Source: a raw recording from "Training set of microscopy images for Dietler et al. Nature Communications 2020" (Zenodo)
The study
The authors gathered phase-contrast images of live budding yeast (Saccharomyces cerevisiae, W303 background) to train YeaZ, a neural network that segments yeast cells. The whole collection includes normally growing cells, cell-cycle-arrested mutants and DNA-damaged cells, in synthetic complete medium with glucose, galactose or raffinose.

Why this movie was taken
It is one of many training recordings, not a test of one treatment, and there are no designated controls. Its genotype, sugar, treatment and any stimulus times are not recorded; the strain codes in the file name are not explained. Per the general methods, cells grew in a CellASIC microfluidic chip and were imaged with a 60x objective. There is one greyscale phase-contrast channel and no fluorescent marker; bright rims around cells are phase halos. The field is 300 x 256 pixels, about 0.108 µm per pixel (inferred), so roughly 32 x 28 µm, and is the authors' crop of a larger image. There are 5 frames, inferred to be in time order; the interval, its evenness and the real times are unknown, so rates cannot be calculated. Contrast is fixed across frames, with no registration, so the whole field may shift.

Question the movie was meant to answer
None specific to this recording is stated. For description: what happens, if anything, to the number, size, shape, position and internal appearance of the cells across the five frames?

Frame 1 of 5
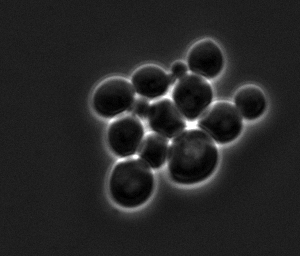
This is a small colony of budding yeast, probably descended from one or a few founders, since daughters tend to stay beside their mothers after division. Each cell is a turgor-inflated protoplast inside a glucan, mannan and chitin wall. In a normal cycle, G1 cyclin-Cdk1 triggers Start once a cell is large enough. Cdc42 then polarizes actin and secretion to one site, where a bud grows; the nucleus divides through the neck, and septation frees a daughter usually smaller than its mother. The movie can test whether this colony keeps budding and enlarging or stalls. With genotype, sugar and treatment unrecorded, an arrest could not be assigned a cause.

The colony holds about 13 bodies at mixed stages. Two are small enough, under 2 µm, to be young buds. One at the upper edge touches both the oval cell, through a short dark stalk, and the diamond-shaped cell below it, so either could be its mother. The other, inside the cluster, is joined by a dark contact to the central cell, its likeliest mother. They suggest that at least some cells have passed Start. The outermost small round cell, about 3.2 µm across, may be a large bud or a separated daughter; phase contrast cannot show whether its neck is closed. Packed inner cells are flattened against neighbours, whereas edge cells stay round. The largest, over 5 µm, contains a paler region, probably vacuole. All cells look dense and intact, with no sign of lysis.

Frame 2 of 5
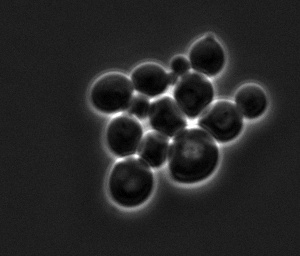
The colony is cycling, at least in part: one cell is now starting a bud while two existing buds enlarge. The outermost upper cell, only faintly pointed before, has pushed out a small nipple on its free side. This is probably bud emergence, with Cdc42-directed actin cables delivering membrane and wall-building enzymes to one patch, where turgor pushes out the softened wall. A mating projection could begin similarly, but no pheromone is recorded; a later constricted neck would favour a bud.

The upper-edge bud has grown from roughly 1.6 to 2 µm across and the inner one is also larger, while their presumed mothers barely change, as expected when secretion is directed into the bud. The upper and left cells have moved slightly outward while the lower ones stayed put, so the wedged inner bud is probably pushing its neighbours apart. The largest cell's pale, probably vacuolar, region is sharper, which a focus change could explain. No cell has lysed.

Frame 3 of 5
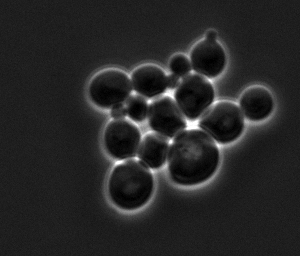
The colony keeps cycling, with polarized growth now under way at several sites. The outermost upper cell's nipple has become a rounded knob about 1.3 µm across on a narrow neck. That favours a bud over a mating projection: in budding yeast, a septin ring holds the neck narrow while secretion expands the bud beyond it.

A second small body has appeared between the two left-hand cells, probably a new bud. The upper cell is the likelier mother of the two, but the body touches the older inner bud just as closely and no neck is resolved. It looks paler than the top cell's knob, so its small size alone does not explain this; it probably lies partly out of focus or in its neighbours' phase halos. The two left-hand cells have moved apart by almost 1 µm, consistent with turgor-driven growth wedging them open.

The inner bud is larger and slightly elongated, and the upper-edge bud slightly larger. A faint body below the latter could be another bud or part of its neck region. The outermost right-hand cell has also enlarged and shifted outward, and its junction with the cell beside it is a little paler, as either a late bud or a growing G1 daughter might look. The packed cells barely change, and none lyses.

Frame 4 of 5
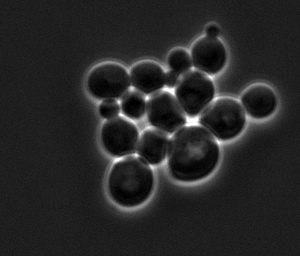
The buds are growing fastest for their size, and on the colony's right-hand side a mother and daughter may be parting. The pale body between the two left-hand cells has become a dense, round bud about 2 µm across, as expected when secretion fills it with cytoplasm and its light path lengthens, though a focus shift could add to the darkening. A short dark bridge now links it to the upper cell, strengthening the case for that cell as mother. Relative to the rest of the colony, the two cells have been pushed about another 0.5 µm apart.

The top cell's bud has expanded further while its neck stays narrow. In other budding yeast work, mitotic cyclin-Cdk1 switches buds from tip-directed to all-round growth, which could explain these rounded shapes. The upper-edge and inner buds are also slightly larger. The inner one's contact with the central cell has paled, weakening the case that the central cell bears it. The faint body below the upper-edge bud is darker and touches both it and the oval cell, so neck or separate bud remains unresolved.

The outermost right-hand cell and the cell beside it have both enlarged slightly, and the dark junction between them has given way to a brighter line. That would fit a daughter whose septum has been cleared, although a tilt or focus change could also brighten a contact. Most other large cells barely change, and none lyses.

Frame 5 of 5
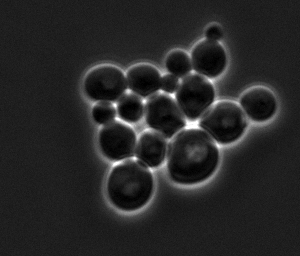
The colony is still budding: the oval cell now joins the probable mothers, and the right-hand cell may be starting a bud. The faint body beside the oval cell has become a distinct round body about 1.7 to 1.9 µm across, with dark continuity toward that cell, so it is most likely the oval cell's bud rather than a neck. Because a yeast mother normally carries one bud at a time, the upper-edge body is then probably another cell's bud; as a daughter already released it would have been unusually small. Its parent remains uncertain.

The right-hand cell has pushed out a small point on its flank, close to where the outermost cell meets it across a bright gap. If the outermost cell is its newly separated daughter, this is probably bud emergence beside the last division site, the axial pattern of haploid cells (PMC7328677). A single frame cannot rule out a distortion left by the parting contact.

The top cell's bud and the left-hand bud have enlarged again, the inner one slightly, and the inner body is now separated from the central cell by a brighter gap. Larger cells change little, apart from slight growth of the central cell. After allowing for a whole-field shift, the oval and upper-left cells have moved outward, as if the new bud is wedging them away from their neighbour.

Pale, probably vacuolar, regions are clearer in several cells, though focus could contribute. Across the movie the colony rises from about 13 to 16 visible bodies by budding, not counting the new point, and without lysis; septation is suggested on the right-hand side but cannot be confirmed.

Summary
This yeast colony grows mainly by budding. After Start, a cell polarizes secretion to one wall site, turgor expands the softened wall there, and a narrow neck separates the bud from its mother. Real times are unknown, so events are placed by frame only.

In frame 1, 13 bodies include two small buds or recent daughters. The top cell pushes out a nipple in frame 2, which becomes a necked bud by frame 3 and reaches about 1.5 to 1.7 µm in frame 5. A bud appears between the two left-hand cells in frame 3 and rounds up to over 2 µm, probably helping to wedge them apart. A faint body beside the oval cell, already hinted at in early frames, becomes distinct by frame 5. On the right, the dark junction between the outermost cell and its neighbour gives way to a bright gap (frames 3 to 4), and in frame 5 that neighbour shows a small point, possibly its next bud.

The two original small bodies grow from about 1.6 to 2.7 µm. Larger cells change less, but the central cell and the right-hand cell enlarge modestly. No cell lyses, and no septation can be confirmed.

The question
The movie answers the descriptive question clearly for number, size and shape, and partly for position and internal appearance. Visible bodies rise from about 13 to 16 (frames 1 to 5), all apparently by budding. Small bodies enlarge most, the outermost right-hand cell grows from roughly 3.2 to 3.6 µm, and the largest cell barely changes. The top cell goes from faintly pointed to budded (frames 1 to 3). The left-hand cells' centres move from about 4.2 to 6.2 µm apart. This starts between frames 1 and 2, before their new bud is visible, and is mostly done by frame 4, so the bud seen in frame 3 need not be its only cause. Pale, probably vacuolar regions become clearer, but focus could explain that. Growth rates, genotype and treatment effects cannot be inferred.

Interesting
First, the right-hand cell and the outermost cell may show a division followed by a new bud. Their junction is dark in frames 1 and 2 and as bright as an ordinary cell contact by frame 4, whereas the top bud's neck stays dark. The point in frame 5 arises beside that junction, where a haploid cell budding axially would place its next bud (PMC7328677). Confidence is moderate for the gap and low to moderate for the bud; later frames, with Myo1 and septin reporters, would test it.

Second, the inner small body may not belong to the central cell. It is joined to that cell by a dark contact in frames 1 to 3, but by frames 4 and 5 a brighter gap separates them, and the central cell grows by a few tenths of a micrometre, whereas in budded yeast most growth goes into the bud (PMC6303054). It could be a released, unusually small daughter, or another cell's bud. Confidence is low to moderate; septin-GFP and a membrane marker with z-stacks would show the necks.

Third, the largest cell, over 5 µm, shows no visible bud in any frame while smaller neighbours bud. It could be an old mother, a cell in a long G1, an arrested cell, or one with a hidden bud. The lack of a visible bud is fairly certain, its cause is not. Longer imaging with Whi5 and histone reporters, plus bud-scar staining, would help. A small lens-shaped feature where the bottom cell meets its smaller neighbour does not clearly grow, and similar patches occur at other tight contacts, so it is probably overlap of cell edges rather than a bud.

